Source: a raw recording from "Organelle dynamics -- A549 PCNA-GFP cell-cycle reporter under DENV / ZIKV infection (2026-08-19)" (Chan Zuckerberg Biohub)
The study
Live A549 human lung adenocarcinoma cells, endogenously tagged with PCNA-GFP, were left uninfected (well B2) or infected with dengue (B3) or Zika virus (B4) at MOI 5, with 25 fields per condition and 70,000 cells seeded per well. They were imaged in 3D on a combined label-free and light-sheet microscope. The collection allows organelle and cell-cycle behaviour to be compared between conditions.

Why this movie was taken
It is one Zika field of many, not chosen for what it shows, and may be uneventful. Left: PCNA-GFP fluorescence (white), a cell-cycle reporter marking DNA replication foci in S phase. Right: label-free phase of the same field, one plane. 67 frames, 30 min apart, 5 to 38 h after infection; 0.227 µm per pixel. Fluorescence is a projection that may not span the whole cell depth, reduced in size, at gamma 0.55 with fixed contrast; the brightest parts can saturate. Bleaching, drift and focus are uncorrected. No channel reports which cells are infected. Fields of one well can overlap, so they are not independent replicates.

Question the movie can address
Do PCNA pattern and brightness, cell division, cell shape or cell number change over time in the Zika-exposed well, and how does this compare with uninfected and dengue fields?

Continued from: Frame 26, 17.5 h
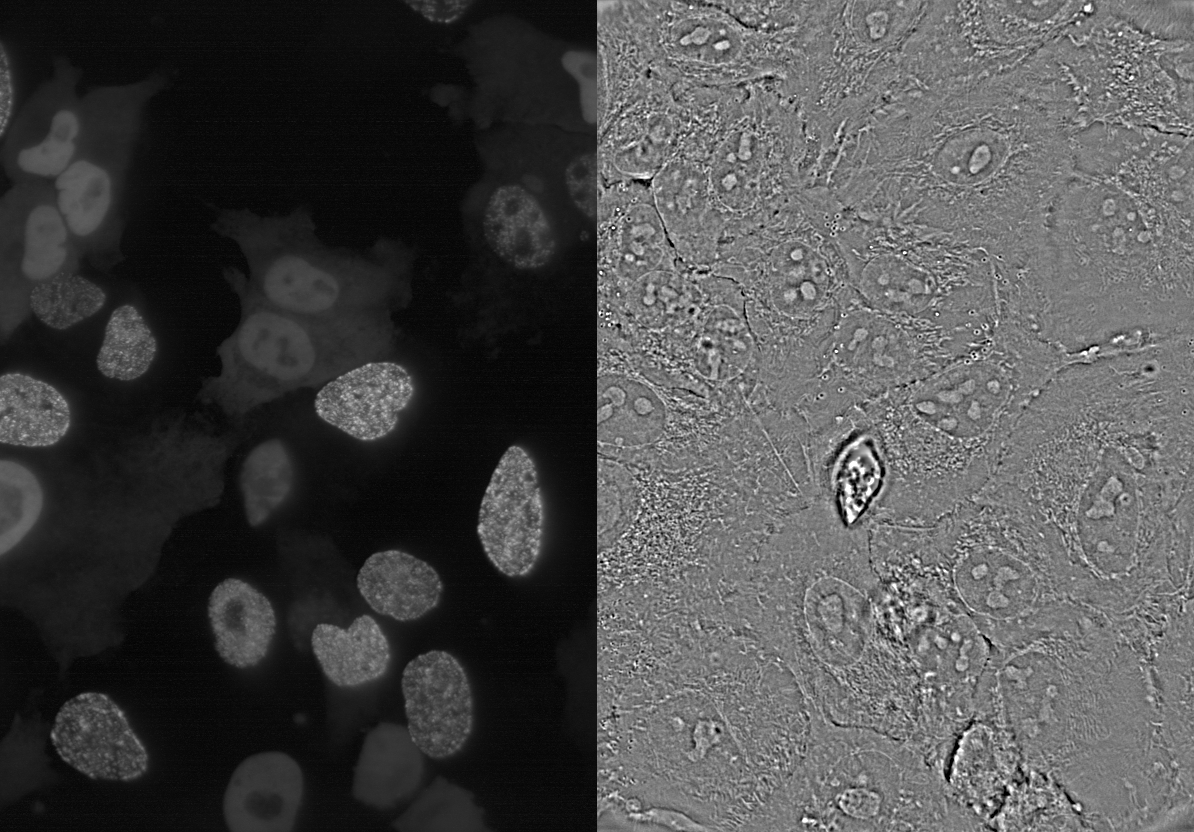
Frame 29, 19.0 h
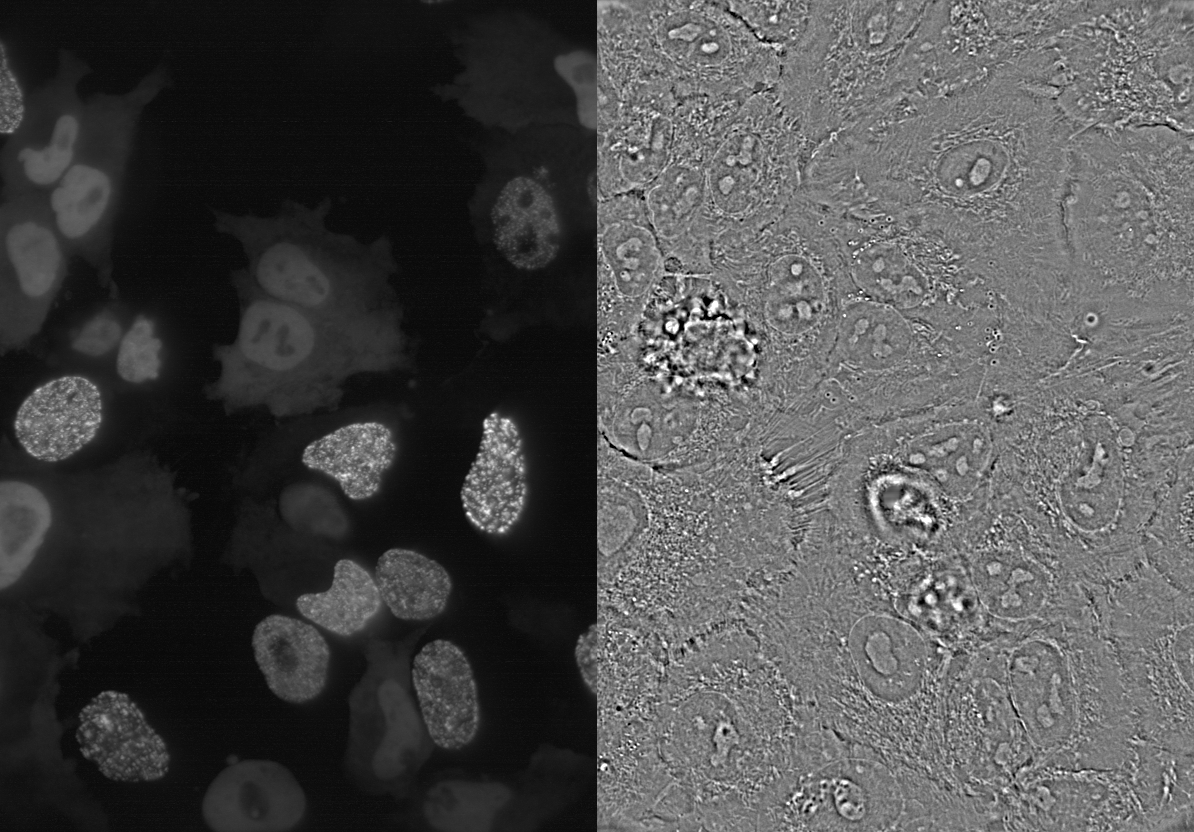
An abrupt cell death appears to begin here as a division finishes elsewhere. Below the upper-left cluster, the two adjoining nuclei that began S phase at 9.0 h still carry fine PCNA foci in flat cytoplasm with visible nucleoli through 18.5 h. By 19.0 h they are shrunken and irregular with most foci gone, and a coarsely blebbing mass covers both. Apoptosis fits this collapse better than mitosis, since PCNA stays confined to two condensed bodies. They probably descend from the rounded pair that finished mitosis at about 6 h, so the death strikes sisters, or one binucleate product, about 10 h into S. Zika is a possible cause, but infection is unmarked.

The lower-edge pair respreads by 18.0 h and concentrates PCNA in two nuclei by 19.0 h, confirming successful mitotic exit. The elongated right-hand nucleus gains larger, brighter foci, consistent with progress through S.

The burst sphere's remains compact into a vesicular cluster within the lobed nucleus's deepening notch, strengthening but not proving engulfment. The retracted cell becomes rounder, still without daughters about 7 h after rounding.

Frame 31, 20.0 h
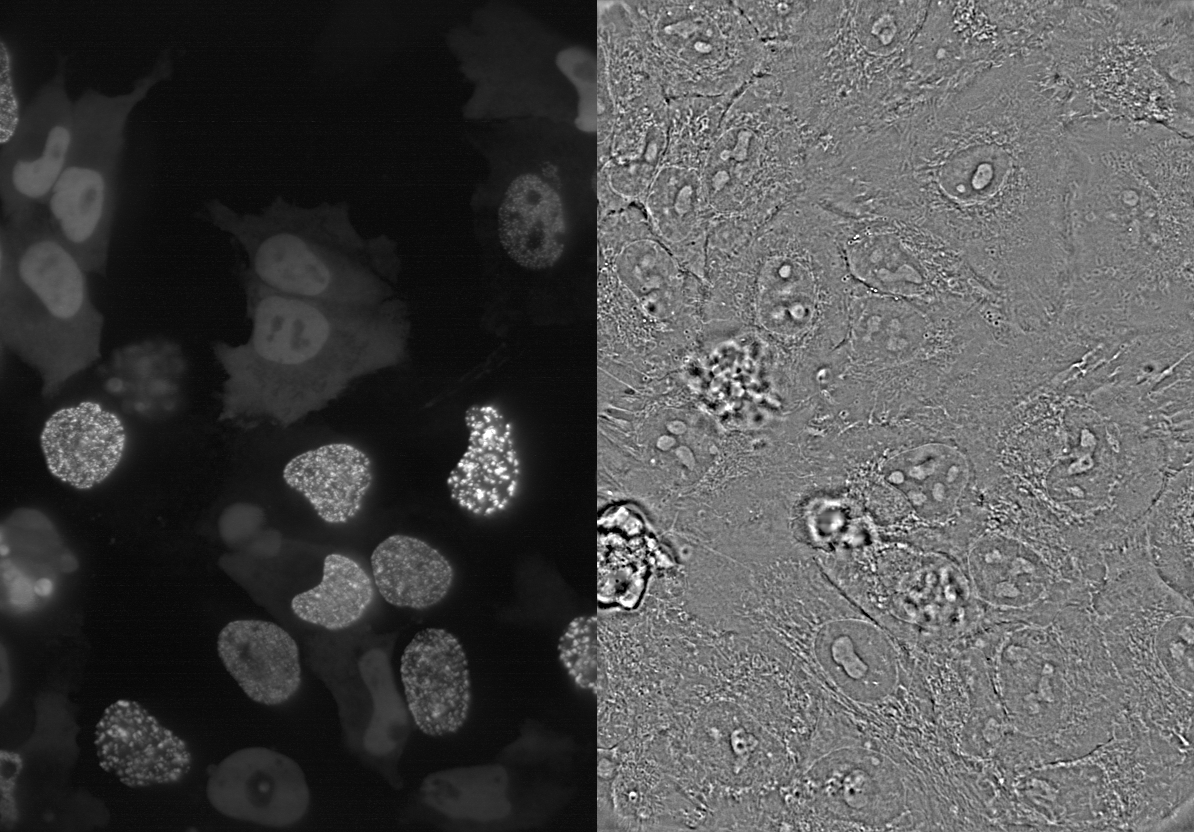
Cell death spreads to a second flat cell as the first collapse proceeds to fragmentation. The two shrunken nuclei of the dying cell or pair break up by 19.5 h into rounded, partly ring-like PCNA bodies amid large blebs. By 20.0 h only faint, dispersed PCNA remains in a smaller granular mass, consistent with apoptosis followed by protein leakage or degradation.

The large flat cell at the left edge has a smooth, intact nucleus at 19.0 h. Within 30 min it pulls in its cytoplasm and concentrates PCNA in bright globules, and by 20.0 h it is strongly refractile. The globules favour apoptosis over mitotic rounding, though part of the cell lies out of view. In other work Zika drives mitochondrial apoptosis in A549 cells, but mostly around 48 h, after the virus has delayed it (PMC8835863). Deaths at 19–20 h would be early for that, and these two cannot be assigned to infection.

The retracted cell shrinks into two unequal, smooth lobes without re-forming nuclei, further favouring death. Nearby nuclei keep their replication foci, and the elongated right-hand nucleus gathers PCNA into coarser, brighter clusters, consistent with later S phase.

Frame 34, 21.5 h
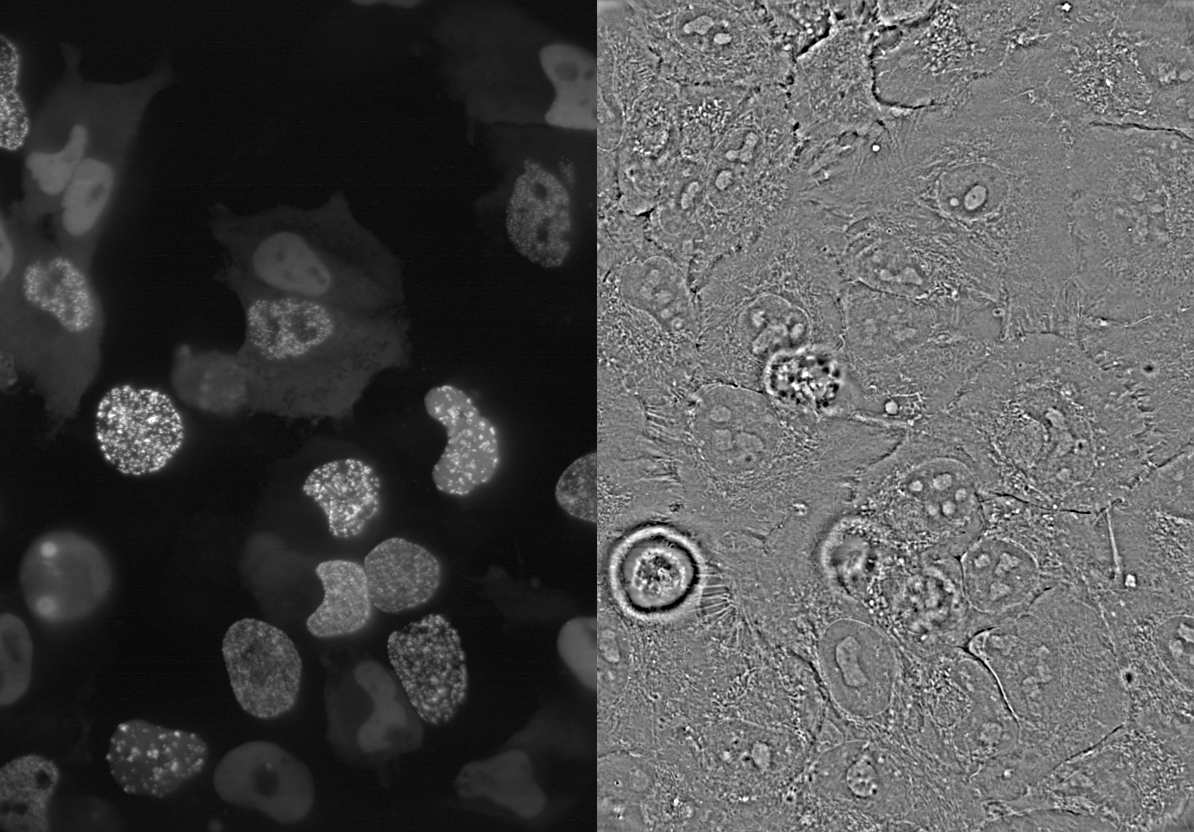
Two nuclei abruptly load PCNA into coarse foci while older S-phase nuclei unload theirs. At 20.5 h, the lowest nucleus of the upper-left cluster and the lower of the two nuclei in the central flat area go from smooth to focal and keep their foci. S entry is plausible, but both also become more irregular and lie near the fragmenting cell, so stress or DNA repair remains possible. The upper central nucleus stays smooth, showing that the pair is not responding synchronously.

The elongated right-hand nucleus loses many bright foci as its diffuse PCNA rises by 20.5 h, consistent with clamp release in late S. The lower right-edge nucleus becomes smooth, probably completing S.

The left-edge cell becomes a smooth sphere with persistent PCNA globules, still favouring death over mitosis. The fragmented mass compacts and moves against the central cell. The retracted cell's lobes merge into one body that fades, suggesting protein leakage or breakdown. Zika's role remains unknown.

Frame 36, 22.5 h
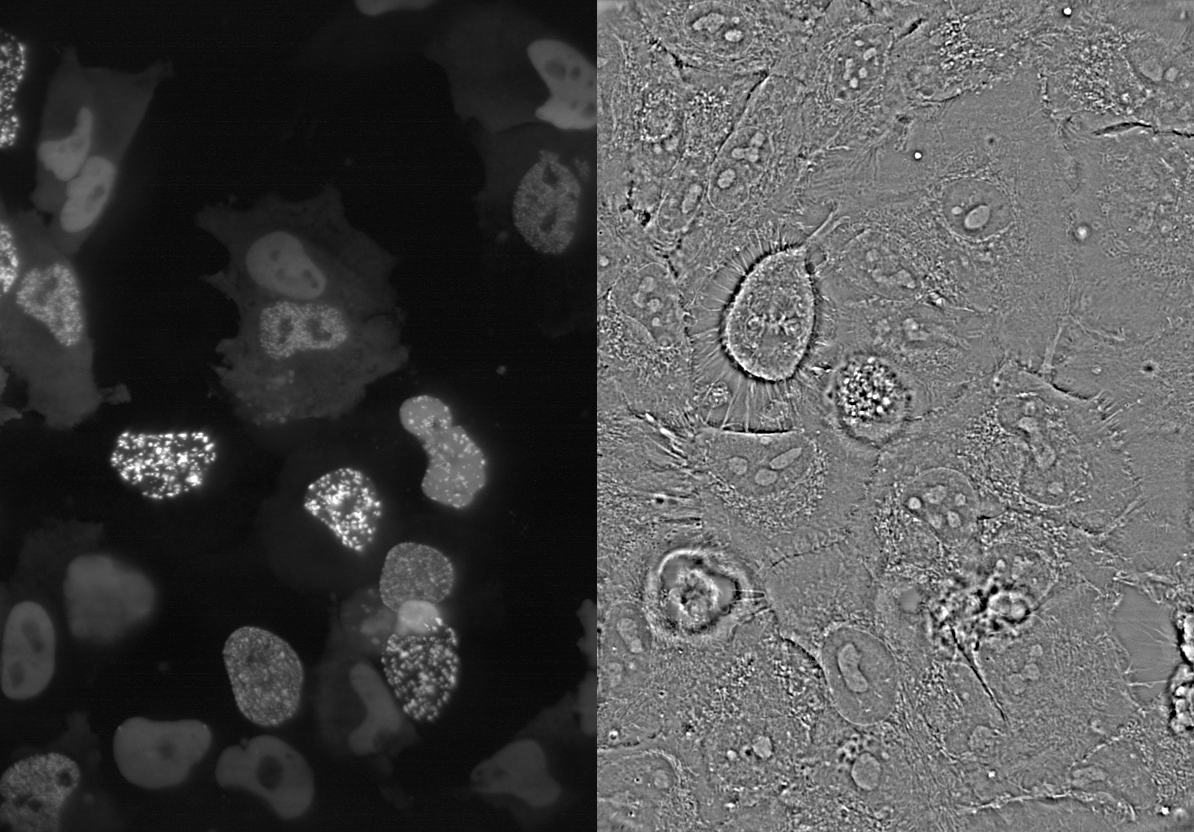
Another cell dies abruptly while division continues beside it. The lobed nucleus, which had held foci since about 11.5 h and curved around the burst sphere's remains since 17 h, is intact at 21.5 h, but by 22.0 h it is broken into dim lobes under coarse blebs. By 22.5 h one compact PCNA body and faint fragments remain between the round nucleus it had adjoined and a larger one below, both of which keep their foci. This fits apoptosis better than mitosis. If that cell had been engulfing the corpse, it has now died itself, but contact need not be the cause; Zika's role remains unknown.

A cell above the round, brightest nucleus enters mitosis by 22.5 h: it retracts on taut fibres around a bar of probable chromosomes. It shows almost no PCNA-GFP, so the reporter misses some cells. Its rounding may flatten the brightest nucleus, whose foci become fewer and larger, consistent with later S. The lower-left nucleus finishes S by 22.0 h, and the smooth right-edge cell retracts then blebs, probably in mitosis.

The left-edge sphere loses its PCNA globules and becomes angular and diffuse, so recovery or late mitosis deserves reconsideration alongside death. The older fragmented mass leaves only faint PCNA specks on the central cell.

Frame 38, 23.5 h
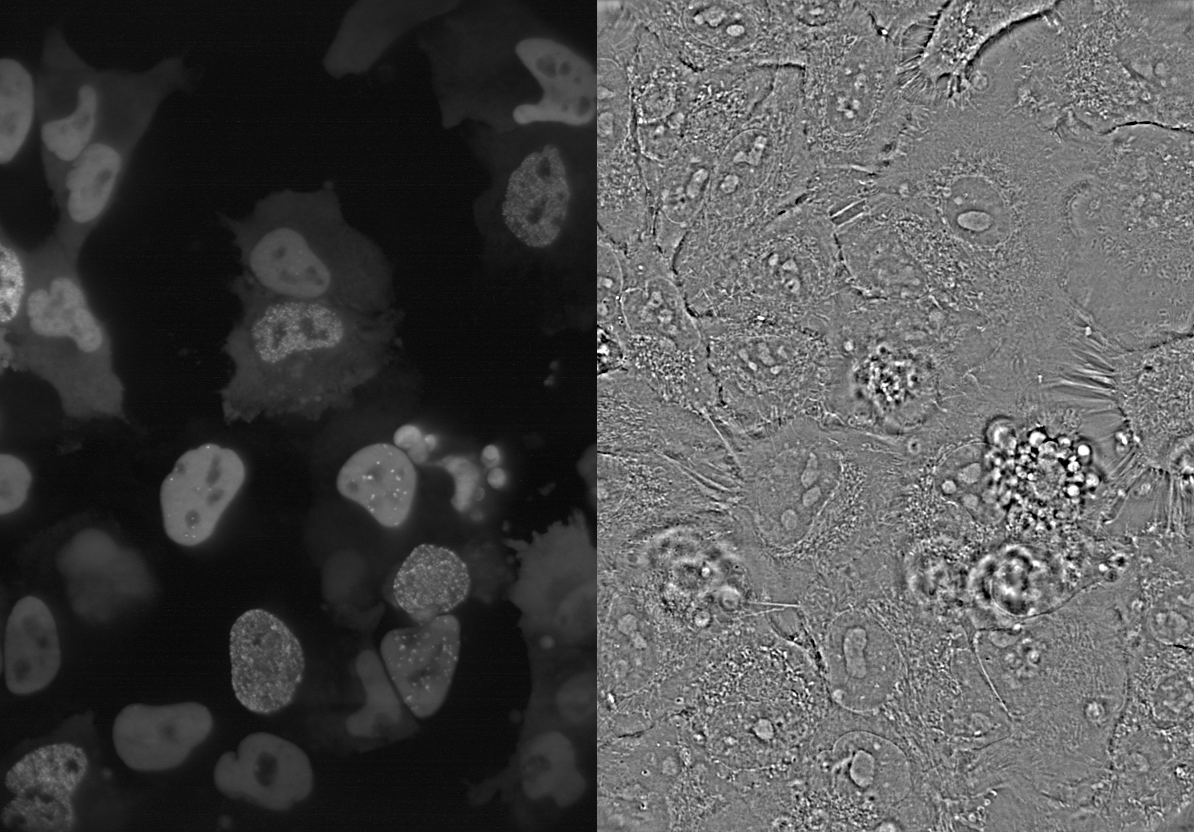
Several cells reach the end of S phase together while another dies. The brightest nucleus and the bright one to its right hold fewer, larger foci at 23.0 h, but by 23.5 h only small dots remain in smooth nucleoplasm. A left-edge nucleus and the larger nucleus below the dead lobed cell do the same, whereas the round nucleus above that corpse keeps its foci. Rapid late clamp unloading explains the losses, and similar S-entry times could explain the coincidence. The lowest nucleus of the upper-left cluster is different: it loaded PCNA only at 20.5 h and is largely smooth by 23.0 h, far too soon for a full S phase, so a brief stress or repair response, or a failed S phase, is possible there.

The elongated right-hand nucleus, with foci already waning, is intact at 23.0 h. By 23.5 h it is several rounded PCNA bodies under dense blebs, so apoptosis probably struck near the end of S; its trigger is unknown. The earlier victim's compact PCNA body is missing at 23.5 h, but its granular bodies remain in phase, so it may simply have left the imaged depth.

The PCNA-poor mitotic cell has respread by 23.0 h, and two nuclei lie there by 23.5 h, indicating division. The right-edge blebbing cell spreads with diffuse PCNA, favouring mitotic exit, while a top-edge cell retracts, probably into mitosis.

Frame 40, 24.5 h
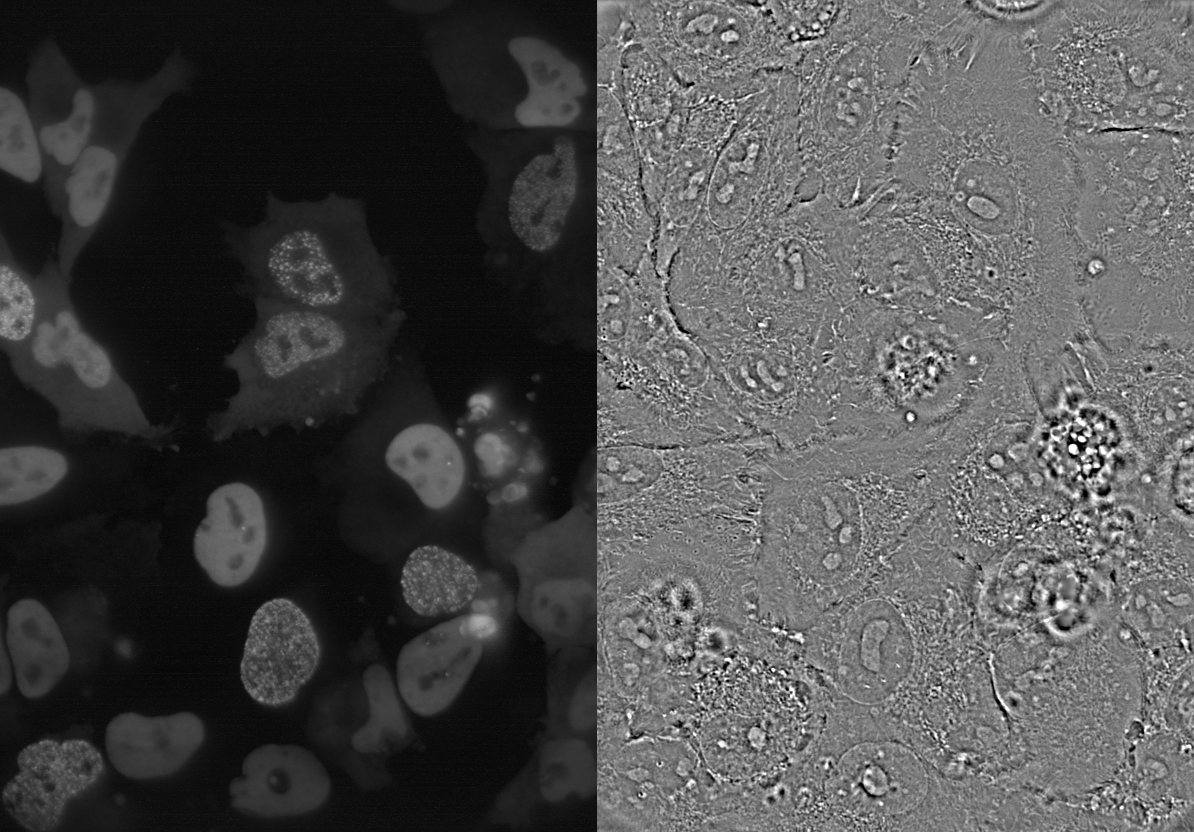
The upper of the two central flat-area nuclei now loads PCNA: it is still smooth at 24.0 h but filled with distinct foci by 24.5 h, about 4 h after the lower one. Because it repeats that switch with no fresh collapse touching it, S entry now looks likelier than stress for both, and the delay suggests they are separate cells. Uninfected nuclei in the same experiment can fill with foci just as abruptly.

The synchronous group completes S phase. The two bright nuclei retain only one or two dots, and the larger nucleus below the dead lobed cell is almost smooth by 24.0 h, so nearly all clamps have been unloaded. The round nucleus that adjoined the dead cell is out of step and keeps its fine foci.

The elongated cell's remains fragment further and dim. The lobed cell's compact PCNA body is visible again by 24.0 h, only about 7 µm from its place at 23.0 h, so it had not leaked away and was probably out of the imaged depth at 23.5 h. The diffuse body at left, probably the former left-edge sphere, abruptly loses its PCNA and leaves vesicles in phase, favouring rupture over the recovery I reconsidered. The top-edge cell has rounded, consistent with mitosis but mostly out of view.

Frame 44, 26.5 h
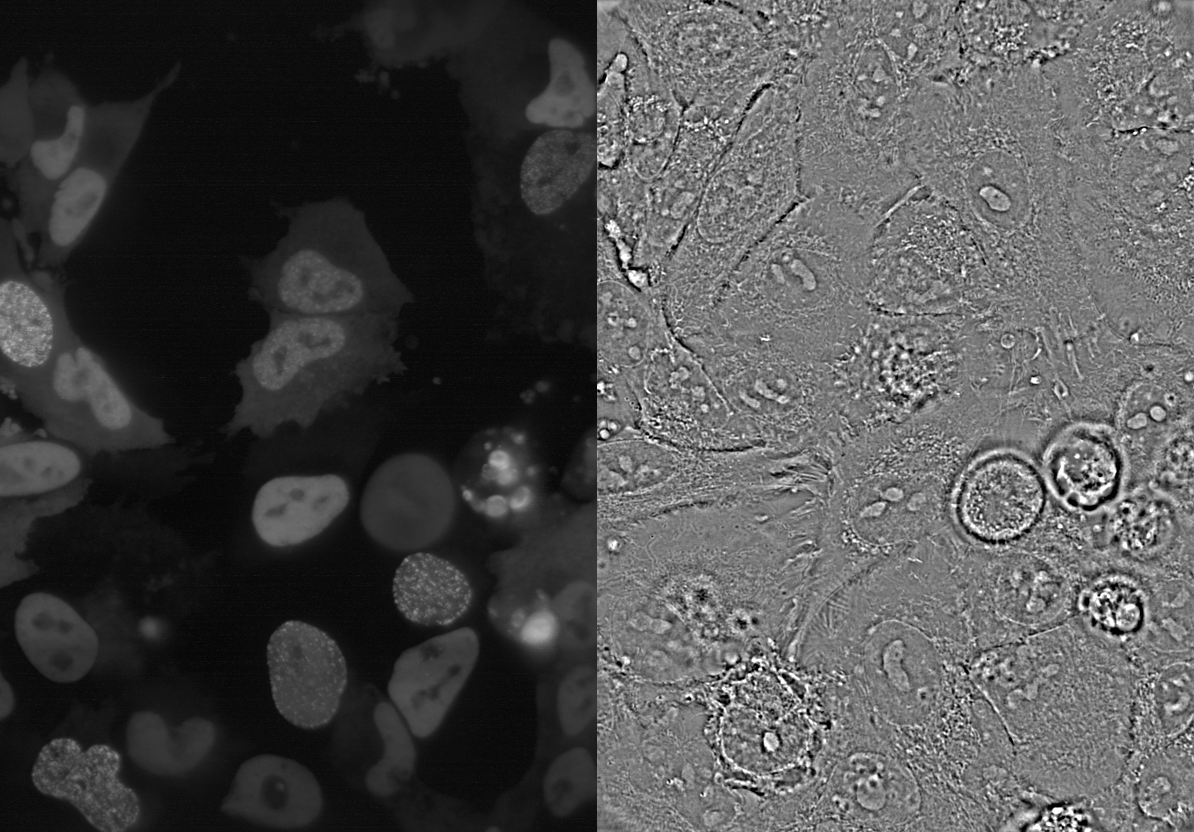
The right-hand bright cell of the group that finished S together now enters mitosis. Its nucleus is intact at 25.5 h as the cytoplasm draws in; by 26.0 h PCNA fills a tapered cell, and by 26.5 h this cell is a smooth sphere with a faint central band, probably aligned chromosomes. Envelope breakdown follows the bulk loss of its foci by about 2.5 h and its last dots by only 1–1.5 h. A left-edge nucleus of the same group also gives way to diffuse PCNA at 26.0 h, so synchrony at S exit carries into mitotic entry, although the other bright nucleus is still intact.

The large oval nucleus below dims and loses most interior foci at 26.5 h, leaving a faint speckled rim, while the neighbouring round nucleus is unchanged; one such frame cannot separate a change of replication pattern from a shift in the imaged depth. The top-edge cell blebs and respreads with weak PCNA, fitting mitotic exit.

The elongated cell's fragments become enclosed in one refractile sphere, perhaps by late swelling. The lobed cell's compact PCNA body drifts away from the round nucleus, leaving it intact. At lower left, the cell that finished S by 22.0 h contracts to a ragged granular rim around an indented nucleus and has not divided; stress is possible.

